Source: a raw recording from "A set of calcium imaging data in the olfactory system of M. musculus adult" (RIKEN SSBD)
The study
In vivo two-photon GCaMP imaging at several stages of the adult mouse olfactory system (sensory neuron cell bodies, their axon terminals in glomeruli, mitral/tufted cells), comparing activity during nasal airflow and during odors at several dilutions.

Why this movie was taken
It is one odor trial of many, in a living, tracheotomized mouse. GCaMP3 (brighter when calcium rises) reports mitral/tufted cells of the olfactory bulb, inferred to be their dendrites in glomeruli. The odor, inferred from the file label, is butyric acid 1:100 for 12 s, with artificial sniffing at an inferred 0.6 s per cycle. Stimulus times were not recorded; onset near 55 s (about 7 s into the clip) is an estimate from sampled trials of the series. Both panels show the same 449 x 24 µm strip, 0.66 µm per displayed pixel. Top: fluorescence in gray. Bottom: dF/F against the 48-53 s mean; black no change, red +30%, yellow +80%, white +150% or more, blue -25%, cyan -50%. 273 frames, 0.102 s apart, each the mean of 3 scans, cover 48.0-75.8 s of 81 s. Smoothing blurs fine detail; motion and bleaching are uncorrected.

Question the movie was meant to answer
Does fluorescence along the strip change around the odor period or with the sniff cycle, and if so where, when and in which direction?

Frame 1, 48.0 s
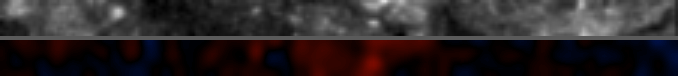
Mitral and tufted cells are the output neurons of the olfactory bulb, and this strip probably crosses their dendrites in several glomeruli. In mice generally, each glomerulus collects the axons of sensory neurons sharing one odorant receptor. Those axons release glutamate onto mitral/tufted apical tufts, while periglomerular and other interneurons inhibit both, so an odor can excite some glomeruli and suppress others. Airflow alone can also drive sensory neurons, partly because many are mechanosensitive, so output cells often carry a sniff-locked rhythm before any odor arrives. Here the tracheotomy separates breathing from nasal flow, and butyric acid will test what odor adds to artificial sniffing. GCaMP3 reports calcium entering with depolarization and spiking, but too slowly to resolve single spikes.

The estimated odor onset is still about 7 s away, so the tissue is at baseline. Resting GCaMP3 signal is patchy, with brighter neuropil patches separated by dimmer stretches, consistent with several glomeruli, though their borders are not certain. A mid-strip stretch sits modestly above its own baseline mean, while the flanks hover around zero with small dips. That could be one phase of sniff-driven or spontaneous activity, but a single frame cannot exclude noise or slight tissue motion.

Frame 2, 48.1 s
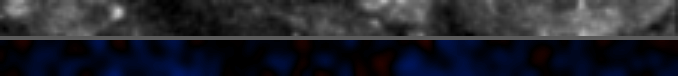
The mitral/tufted dendrites are still at baseline, and the bright mid-strip neuropil is probably clearing a small calcium load. Within 0.1 s it falls from about 8% above its own mean to about zero, while most of the rest of the strip sits a percent or two below. GCaMP3 generally takes several hundred milliseconds to lose its calcium. The resting mean can already include some active calcium, however, so a fall this small needs only the first part of a decay.

The lost rise spanned roughly 60-100 µm, about the width of a glomerulus and too broad for independent pixel noise alone. The neuropil stays in register to within about 0.1 µm, so sideways movement is an unlikely cause, although a small movement in depth remains possible. A brief airflow-driven input to one glomerulus fits better, but two frames cannot show a rhythm. A return on the 0.6 s sniff cycle would support it, and any odor response will have to exceed this fluctuation.

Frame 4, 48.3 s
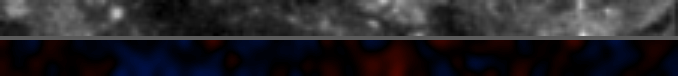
The mitral/tufted dendrites are still at baseline, and the bright mid-strip neuropil has probably begun to take up calcium again. Its signal reached about 4% below its mean at 48.2 s and is about 2% above it now, with the strongest rise, close to +10%, at a small patch. The shallow dip elsewhere lifts more patchily and lingers in the dim stretch beside the isolated bright spot, where low resting GCaMP3 makes dF/F especially noisy. Synaptic inhibition of one glomerulus would not readily explain such a scattered pattern.

A fall and a new rise within 0.3 s could be the trough of a sniff-driven cycle, or spontaneous input to one tuft. The neuropil has not visibly moved sideways, so its sharp edges are an unlikely source of this change. Less than one cycle has passed since 48.0 s, so the 0.6 s sniff rhythm cannot yet be tested. A real rhythm should bring the signal to a peak near 48.5 s.

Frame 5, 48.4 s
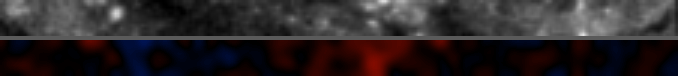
Mitral/tufted dendrites in the mid-strip neuropil are probably taking up calcium, because this rise builds where the first one faded. Over 0.1 s it spreads from a small patch to some 50-80 µm and averages about +7%, with its strongest point, beside the bright neuropil, near +17%. The dim stretch near the isolated bright spot remains slightly low and the far flank stays mixed, so this is not a strip-wide brightening.

Growth over consecutive frames suits sensory axons, probably driven by airflow, exciting the tufts of one or two glomeruli. The 48.0 s frame could then have caught the peak or decline of an earlier cycle. Movement in depth remains possible, since the peak lies where bright neuropil meets darker tissue. A gradual decay, then another rise about 0.6 s later, would support sniff locking. None of this is odor-evoked if the onset estimate holds.

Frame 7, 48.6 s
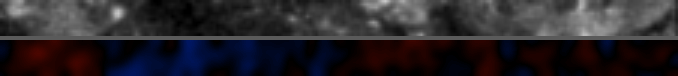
The mid-strip mitral/tufted dendrites are probably clearing a small calcium load. Their rise crests at about +9% in the bright neuropil at 48.5 s and fades to about +5% now, while the neighboring stretch is already back at its mean. The crest comes about 0.5 s after the raised signal at 48.0 s, which is compatible with one 0.6 s sniff. This stepwise fall fits a weak airflow-driven or spontaneous transient, and the tissue has not moved measurably sideways.

Beside it, the dim stretch dips a little further, by about 4% over some 100 µm. The end flank beyond the isolated bright spot rises by about 5%. Glomeruli active at different sniff phases, or interneurons inhibiting some tufts, could produce such opposed changes, but they are close to the flicker and a small shift in depth cannot be excluded. A mid-strip return near 49.1 s would support sniff locking.

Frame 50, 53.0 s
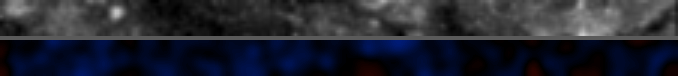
The bright mid-strip mitral/tufted neuropil is following the artificial sniffs, about 2 s before the estimated odor onset. Since 48.6 s it has risen and fallen by roughly 8-10% around its mean on every cycle, peaking near 49.1, 49.7, 50.4, 50.9, 51.6, 52.1 and 52.7 s. The spacing averages 0.6 s, the inferred sniff period, so airflow probably drives its sensory axons without odor. The present low follows the 52.7 s peak and is the next trough.

The dim stretch carries a weaker rhythm of a few percent, with two larger rises of about 10% near 51.5 and 52.1 s that are not sustained. The end flank pulses by only about 2%, and the far half hardly at all. Such uneven coupling favors calcium in particular glomeruli over movement of the whole strip, and the tissue stays in register to within a fraction of a micrometer. No tuft has held a raised or lowered signal for longer than a sniff, so baseline here means rhythmic airflow drive, not silence.

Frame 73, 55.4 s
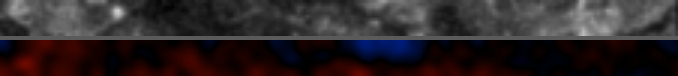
The mitral/tufted dendrites show no clear odor response around the estimated onset, and the bright mid-strip neuropil keeps its airflow rhythm. It peaks near 53.3, 53.9, 54.5 and 55.1 s and is low at 53.6, 54.2, 54.8 and now at 55.4 s. Every low keeps the 0.6 s spacing, as expected if each sniff rhythmically excites its sensory axons. The present dip, about 10%, is no deeper than earlier troughs, so there is no sign yet of odor-driven inhibition.

Along one long edge of the strip signal is up by about 4%, in tissue that has not moved sideways by more than about 0.1 µm. That is within the flicker of the dim stretch, but it could be the first odor input. The end flank beyond the isolated bright spot has stayed about 3% raised from 54.7 s, outlasting a full sniff, perhaps from early odor or spontaneous input, though slow drift could mimic this.

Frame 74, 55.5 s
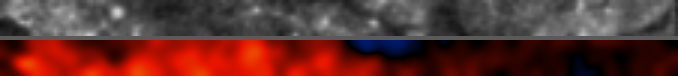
The mitral/tufted dendrites in one half of the strip are probably starting their odor response, as butyric acid drives sensory axons to release glutamate onto their tufts. Within 0.1 s, GCaMP3 signal rises to about +15-35%, and higher in patches, over roughly 200 µm, from the end flank past the isolated bright spot and through the dim stretch to the mid-strip neuropil. That is probably more than one glomerulus, recruited almost together, as one odor-laden sniff could do.

The other half gains only about 4%, and the rise stops beside the bright mid-strip neuropil, one edge of which is still at its sniff trough. Such regional selectivity, several times larger than the airflow rhythm and with no sideways shift of the tissue, favors calcium entry over strip-wide movement. The dim stretch visibly brightens too, so its gain is not just noisy dF/F. Persistence through the next sniffs would confirm the response; the isolated spot itself gains proportionally less than nearby neuropil.

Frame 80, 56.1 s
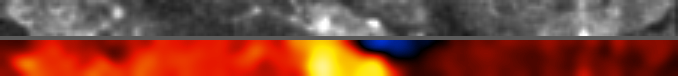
The mitral/tufted dendrites are now in a clear odor response, with tufts differing in timing and in sign. Signal across the dim stretch climbs to about +66% at 55.7 s, then falls to roughly +35% by 56.1 s. The adjacent 50 µm of mid-strip neuropil starts weaker, overtakes it to average about +86% at 55.8 s, above +100% in places, and largely holds that level. Thin processes between the two also brighten briefly. Probably one sniff drove both, with stronger or longer-lasting sensory drive sustaining the mid-strip tuft. The end flank stays moderately raised, and the far half gains about 15%.

The mid-strip response ends abruptly at the bright neuropil that carried the airflow rhythm, suggesting a glomerular border. There the sniff peak due near 55.7 s fails to appear: signal stays about 8-14% below its mean, and about 20% at the lowest point. The tissue is stable, so odor has probably suppressed this glomerulus, through interneurons recruited by its excited neighbors or through reduced firing of its own sensory axons. Calcium imaging of the tufts cannot tell these apart.

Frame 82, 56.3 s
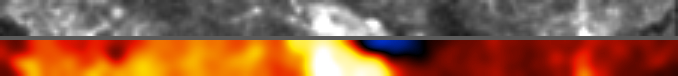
The mitral/tufted dendrites are taking up a second load of calcium, probably driven by the next odor-laden sniff. The new climb begins in the dim stretch and mid-strip tuft together between 56.1 and 56.2 s, about 0.6-0.7 s after the first. That matches the inferred sniff cycle and confirms that the response persists. Calcium had not cleared between sniffs, so the loads sum: the end flank goes from about +27% to +44%, the dim stretch from about +34% to +58%, and the mid-strip tuft from about +70% to +125%, with parts at least +150%, where the scale saturates.

The suppressed bright neuropil beyond the sharp border misses this sniff as well. It stays about 10% low on average, up to about 20% locally, without deepening as the tuft strengthens. That does not argue against inhibition, because a tuft already stripped of its airflow drive has little calcium signal left to lose. In the far half most neuropil is now up by about 20%, and one bright process reaches +35-55%. This is well above baseline flicker, so weaker recruitment there is likely, although out-of-focus light may contribute.

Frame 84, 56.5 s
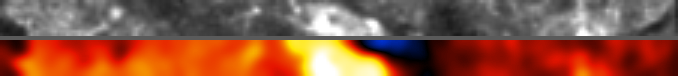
The mitral/tufted dendrites are just past the second sniff's peak. The dim stretch crests at about +58% at 56.3 s, and the end flank, mid-strip tuft and far half at 56.4 s. By 56.5 s the dim stretch has slipped to about +46% and the end flank to +38%, so calcium clearance there probably now exceeds entry. The mid-strip tuft eases less, from about +129% to +120%, with fewer places at the top of the scale. This repeats the order seen after the first sniff and makes a real difference between tufts more likely: sensory input to the mid-strip tuft is probably stronger or longer-lasting.

The far half averages about +23% at 56.4 s and +21% now. It rose with the same sniff and lies far above its baseline flicker of about 1%, so weak recruitment is more likely than noise. The bright neuropil beside the tuft still shows no sniff pulse and stays about 10% low, consistent with continued suppression while the tissue holds still.

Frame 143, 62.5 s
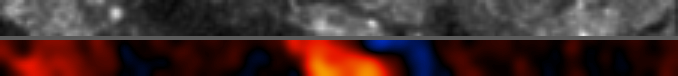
The mitral/tufted dendrites have probably adapted to butyric acid: if the estimated onset holds, odor is still flowing, yet the response has shrunk and narrowed. Most of this came early. Successive sniff peaks in the mid-strip tuft averaged about +129%, +109%, +70% and +55% between 56.4 and 58.1 s, then stayed near +52-62%. The dim stretch settled to within a few percent of baseline and its thin processes have faded. Receptor adaptation in sensory neurons, or interneurons reducing glutamate release from their axons, could do this. The end flank keeps pulsing up to about +20-25%, so it and the dim stretch, which rose together, now look like separate units.

Drive still arrives with each sniff. The tuft dips near 62.1 s, peaks near 62.3 s and sinks again by 62.5 s, with a weaker parallel rise in the end flank. The far half keeps only about 3-5% of its gain. The bright neuropil beside the tuft stays about 10% low, with at most a few percent of pulse left, so its airflow drive has now been suppressed for about ten sniffs. A low limb farther along, which had little rhythm before, may be displacement, since the far tissue has slid by about 0.2-0.3 µm.

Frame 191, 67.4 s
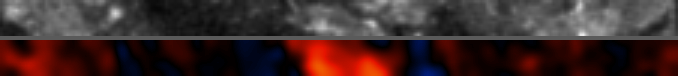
The mid-strip mitral/tufted tuft has settled into a sustained, sniff-locked response, so most of its adaptation came before 62.5 s. Its average calcium signal still swings from about +24% at 66.9 s to about +51% at 67.1-67.2 s, with the strongest point near +80%, roughly eight 0.6 s cycles after the 62.3 s peak. The end flank also keeps pulsing, up to about +21%, and over many cycles leads the tuft by some 0.07 s. Before odor they pulsed almost together, so the lag probably reflects different odor drive. The dim stretch pulses by only a few percent, so it retains weak sniff-driven input though its sustained gain is gone.

The suppressed bright neuropil regains small pulses from about 63.6 s, lowest when the tuft is weakest and close to its mean as the tuft peaks. That is weak airflow drive escaping suppression, or blurred tuft signal. At 67.4 s, instead of falling toward its trough, it edges up to about +3%, a possible first release. One far-half spot is raised without pulsing, and slight displacement explains it at least as well as a recruited dendrite. The odor should end near 67 s, but the excited tuft shows no clear shutdown yet.

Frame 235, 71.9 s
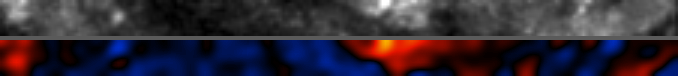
Odor drive has evidently ended, and two adjacent mitral/tufted neuropils swap roles. The tuft that responded to butyric acid shuts off: its signal decays from about +51% at 67.2 s to baseline by 68.0 s, with a time constant near 0.4 s, and then sits about 5-9% below it. Meanwhile the bright neuropil that was suppressed beside it surges from about +3% at 67.4 s to about +50% at 67.7 s and +60% at 68.3 s. It then pulses on every 0.6 s sniff. This reciprocal switch, about 12 s after onset, suits release from odor-driven suppression with a post-inhibitory rebound above its former airflow response. An excitatory response of its sensory axons to odor removal could also contribute.

The tissue begins to slide later, mostly between about 68.8 and 70.5 s, and ends about 2 µm sideways. Displacement therefore did not start the rebound, but it probably inflates the raised level afterward and explains the fixed streaks in the far half and beside the isolated spot. Peaks near +40% at 71.8 s still ride on that offset, so airflow drive has returned. Most of the end flank is back at baseline by 70 s, and its narrow raised edge is probably displacement. The dim stretch is about 5% low, perhaps from reduced drive.

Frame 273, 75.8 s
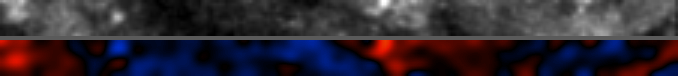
The bright mid-strip neuropil still takes up and clears calcium with each airflow cycle, while the tuft that answered butyric acid stays off. The bright neuropil climbs from about +20% at 75.2 s to about +45% at 75.5 s, above +70% at its brightest point, then falls to near +20% by 75.8 s, peaking seven 0.6 s cycles after 71.3 s. It followed airflow before the odor too, so airflow is a likelier drive than lingering odor, which should have favored the former responder. That tuft remains about 4-8% below baseline with a rhythm of only about 2%, weaker than before the odor, so its airflow drive or excitability may still be reduced.

The end flank joins in one pulse: its dendrites average about +8% at 75.5 s, near +18% at most, then fade. Its rhythm has otherwise been slight, so this is no sustained return. The far half's fixed streaks show that the tissue shift persists but barely pulses, which supports calcium as the source of the rhythm. Displacement probably inflates the bright neuropil's offset from baseline and its pulse size. The far half averages close to its baseline, so strip-wide bleaching is a weak explanation for the low tuft.

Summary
Odor-activated sensory axons release glutamate onto mitral/tufted tufts in glomeruli. Each artificial sniff renews that drive, while adaptation and interneurons limit it. From 48.0 to about 55.4 s the bright mid-strip neuropil followed airflow alone, swinging by about 8-10% every 0.6 s, with weaker pulses in the dim stretch and end flank. At 55.5 s roughly 200 µm of dendrites, from the end flank through the dim stretch to the mid-strip tuft, took up calcium almost together. A second sniff added to this load, and the tuft averaged about +129% near 56.4 s, with parts at least +150%. At the same time the bright neuropil beside it lost its airflow pulses and stayed about 10% low.

The response then adapted within about 2 s. By 58.1 s tuft peaks had fallen to about +55%, then pulsed with sniffs near +45-60% until 67.2 s, while the dim stretch was near baseline by 62.5 s and the end flank kept smaller pulses. From 67.4 s the tuft shut off within about 0.6 s, as the bright neuropil surged to +50-60% and resumed sniff-locked pulses through 75.8 s. The tuft ended 4-8% below baseline.

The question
Yes: fluorescence changes in both ways and in both directions. The rise at the end flank, dim stretch and mid-strip tuft starts at 55.5 s, peaks at 55.7-56.4 s, and persists in the tuft and end flank until about 67.4 s. The far half gains about 20% briefly. The bright mid-strip neuropil decreases over the same 12 s, losing most of its sniff pulses, then rebounds. The sniff rhythm is present before, during and after odor, but odor moves it from one neuropil to another. Tissue shift does not explain the suppression, because the strip moved by less than about 0.6 µm until 67.4 s and a static shift would not remove the rhythm. Three repeat trials show the same excitation, a weakened rhythm there during odor and the rebound; in one, movement of 2-3 µm raised the signal there from about 58 to 65 s. The later slide of about 2 µm inflates the bright neuropil's late level and makes fixed streaks at 75.8 s. Stimulus times were not recorded, so the match to the odor rests on the 12 s duration.

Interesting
1. The dim stretch responded and then returned to near baseline, while the mid-strip tuft rose further and stayed active. Their glomeruli may differ in receptor affinity, adaptation or presynaptic inhibition. I am fairly sure of the difference, since repeat trials show it, and unsure of the cause. Imaging sensory terminals and mitral/tufted tufts together, across dilutions, would show where it arises.

2. The end flank pulsed by about 5% during odor but less than 2% before and after it, whereas the bright neuropil pulsed most in air alone. Odor may strengthen sniff coupling in some glomeruli and weaken it in others. I am fairly sure of this, although GCaMP3 can miss weak input. Air-only trials at varied sniff rates, and with airflow stopped, would test the airflow drive.

3. The bright neuropil was suppressed during odor and rebounded when it ended, mirroring the adjacent tuft. Interglomerular inhibition is one candidate: in awake mice, suppression of mitral/tufted glomeruli scales with excitation of others nearby (PMC11908152). Inhibition of its own sensory neurons is another, as inhibitory odor responses occur in sensory terminals (PMC7335155). I am confident of the suppression and rebound, not of the source. Terminal imaging, then local GABA receptor block, would separate these.

